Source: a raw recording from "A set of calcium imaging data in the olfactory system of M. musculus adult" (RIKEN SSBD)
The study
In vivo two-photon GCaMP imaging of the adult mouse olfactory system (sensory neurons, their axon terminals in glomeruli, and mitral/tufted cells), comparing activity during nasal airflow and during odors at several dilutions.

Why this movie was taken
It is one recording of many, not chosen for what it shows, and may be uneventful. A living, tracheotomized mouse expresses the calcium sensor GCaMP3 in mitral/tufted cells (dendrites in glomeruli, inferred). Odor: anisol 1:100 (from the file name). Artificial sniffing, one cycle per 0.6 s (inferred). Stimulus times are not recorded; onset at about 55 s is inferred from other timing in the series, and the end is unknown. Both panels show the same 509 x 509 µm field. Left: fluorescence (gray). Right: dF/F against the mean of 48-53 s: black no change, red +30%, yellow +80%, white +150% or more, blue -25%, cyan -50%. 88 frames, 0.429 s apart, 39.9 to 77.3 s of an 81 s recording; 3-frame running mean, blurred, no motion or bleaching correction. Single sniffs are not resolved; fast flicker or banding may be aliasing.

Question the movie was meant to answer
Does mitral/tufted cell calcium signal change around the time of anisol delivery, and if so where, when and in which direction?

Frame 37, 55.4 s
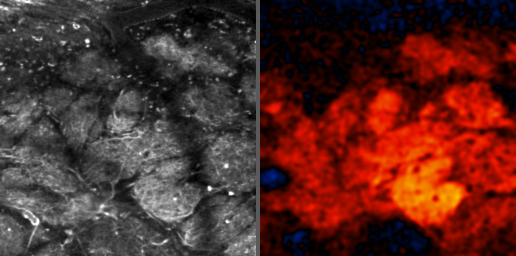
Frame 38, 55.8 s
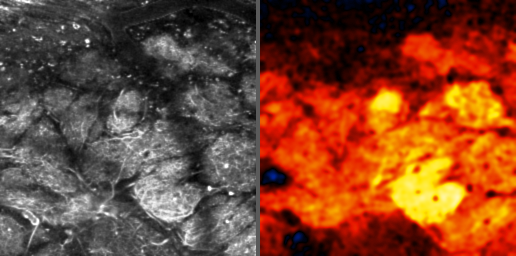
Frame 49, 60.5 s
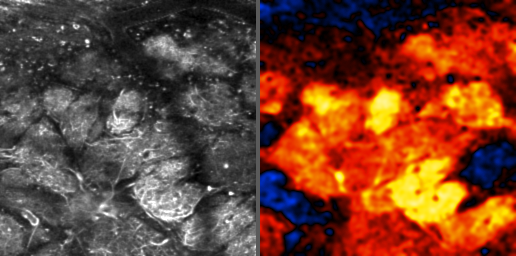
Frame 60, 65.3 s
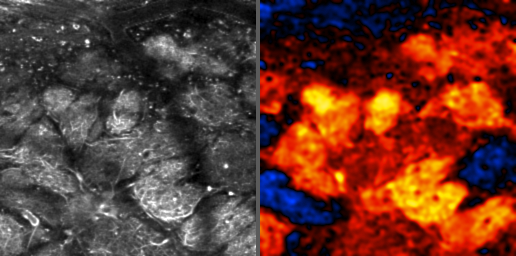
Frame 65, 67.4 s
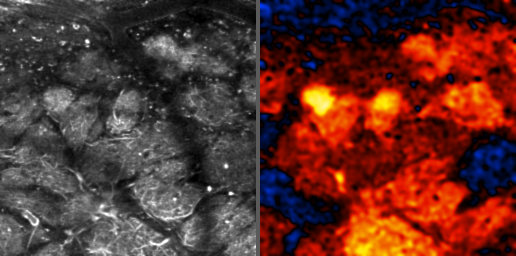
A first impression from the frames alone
Weak, late odor responder becomes one of the strongest glomeruli just as the others shut off. Seen: at 55.4 s this glomerulus stays near reference. It rises moderately and late, then fades to about 20%. At 67.4 s, in the same frame in which the large glomerulus collapses, it jumps, reaching about 107% by 68.3 s, and then decays over about 8 s with a sharp border. Notes report the late rise in two other anisol recordings of this field. Established: odors can evoke off-responses and inhibition between glomeruli, and strong odor can drive receptor neurons into depolarization block. Inference: besides rebound or released inhibition, a very sensitive receptor population could be blocked by 1:100 anisol and fire as the concentration falls back through its working range. The missing fast onset transient weakens that idea. An odor-line artifact remains possible.

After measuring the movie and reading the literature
A glomerulus fires hardest when the smell stops
In one mouse smelling anisole, one smell-processing unit of the brain responds moderately when the odor starts, fades, and responds almost twice as strongly as most of its neighbours switch off, in 3 of 3 recordings; such "off" responses are already known, and the cause was not tested here.

The cause of this response cannot be tested here: no blank trial, odor trace, dilution series or sensory-terminal recording was available. What follows is firm on what is seen and weak on why.

Anisole at 1:100 drives most glomeruli in the field for about twelve seconds, after which most fall together. One glomerulus at the lower edge rises later than the strongest glomerulus (0.37-0.54 s at half-rise, 3 of 3 movies), fades to about 28%, and then jumps as the others fall. Its off-peak is 1.79, 1.77 and 1.92 times its on-peak in the three movies, a ratio that a constant display offset cannot create. Pre-odor noise is below 3%. Drift is at most 0.2 pixel, and off-maps correlate at 0.96-0.97 across trials. The three-frame mean smears timing by about a frame on each side but cannot make a bounded signal lasting seconds; both panels are the same data, so the colour map is not independent support. The excerpt hides the first 39.9 s.

The first reading needs narrowing. Silence at 55.4 s is seen in 1 of 3 movies. The glomerulus is not alone: 5 of 35 automatically drawn, over-split regions rise by more than 20 points at offset in every movie, though off exceeds on throughout in only 3 of 35, one of which may be part of the same glomerulus. The decay is slow, tau 2.6-3.3 s against 1.0-1.7 s next door, so activity probably outlasts the odor step (inference).

I favour a true offset response (about 88%), with release of inhibition while residual odor still drives the cells as the likeliest cause (about 45%). Evidence against this is real: only 3 of 18 regions that sagged by more than half rose clearly at offset, and regions held below baseline barely rebounded. Receptor-neuron block or adaptation (about 20%) is weakened, not excluded, by the late onset. Rebound or afterdischarge is about 18%. A second anisole puff is unlikely, because the large glomerulus falls smoothly, but a contaminant or flow transient at the valve switch remains open (about 12%). Whether on and off use the same dendrites is undecided: map correlation within the glomerulus is only 0.40-0.58.

The record has no paper text, and the parent paper was not found. Offset-active output glomeruli are known (PMC13066794), as are rare OFF glomerular regions (PMC3578271), mitral off-responses (PMC4219419) and weaker responses to stronger odor (PMC11908152). What is left is one example, in one field, of a glomerulus answering both onset and offset, more strongly at offset.

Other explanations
1) Reader's idea: sensitive receptor neurons blocked or adapted by 1:100 anisole, active again as concentration falls. SEEN in its favour: two peaks and a slow tail. Against: a more sensitive input should lead at onset, but LC lags in 3 of 3; not fatal, since the highly responsive upper-left glomerulus also rises late. Untested. About 20%. 2) Post-inhibitory rebound or feedback afterdischarge without residual odor. For: persistent post-odor activity is known. Against: regions below baseline barely rebound; LC plateau is above baseline. About 18%. 3) Delivery artefact (second puff, valve or flow transient, contaminant in the offset line). For: no odor trace, no blank, same in every trial. Against: a second anisole puff should re-excite the large glomerulus, which falls smoothly; continuous contamination should show before odor, where LC is flat. A glomerulus-specific contaminant or a flow transient at the valve switch is not excluded. About 12%. 4) Motion, focus, bleaching, clipping, splicing, averaging: about 1%. Other: about 4%.

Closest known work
Nearest: PMC13066794 (opened, passages read): mitral/tufted dendrites in mouse glomeruli, two-photon calcium imaging, anisole in one panel; distinct glomeruli active for seconds after offset; mentions rebound excitation. Differs: ON and OFF sets called nearly mutually exclusive, whereas LC is in both; different odor delivery; no concentration series. PMC3578271 (opened): OFF responses in 2% of 91 responding glomerular regions and 3% of responding juxtaglomerular cells, OFF cells checked with different durations; differs: pure OFF, other label. PMC11908152 (opened): nearly half of output glomeruli respond less at higher concentration, explained by inhibition; differs: separate concentrations, no offset peak in the passages read. PMC4219419 (opened): occasional mitral off-responses in long stimuli. PMC3610170 (opened): apparent offset responses from sniff bursts in awake mice; unlikely here if sniffing was artificial, which is itself inferred. PMC8059884 (opened): varied glutamate input, including slow return after offset. Left as new: only the particular case of one glomerulus in both sets, with off about 1.8 times on.

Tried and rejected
Ordering LC's rise against the large glomerulus's fall by reconstructing single frames: it rings, and calcium decay hides the end of firing; no order claimed, though LC jumps in the frame before the large one falls in Anisol_6. Same dendrites serving on and off: an earlier mask gave map correlation 0.73-0.74 (two movies), but a box wholly inside LC gives only 0.52, 0.58 and 0.40, so shared and partly different dendrites are both possible; not claimed. LC as the only offset responder: rejected, 5 of 35 regions. Sag predicts offset rise: rejected as a rule, 3 of 18. Colour inversion is approximate: for Anisol_6 it gives 79% against 89% read from one median colour. First ROI 'LeftSm' missed its glomerulus and was replaced. Odor duration of about 12 s comes only from the traces. Searches on depolarization block and rebound gave no direct match in titles and abstracts.

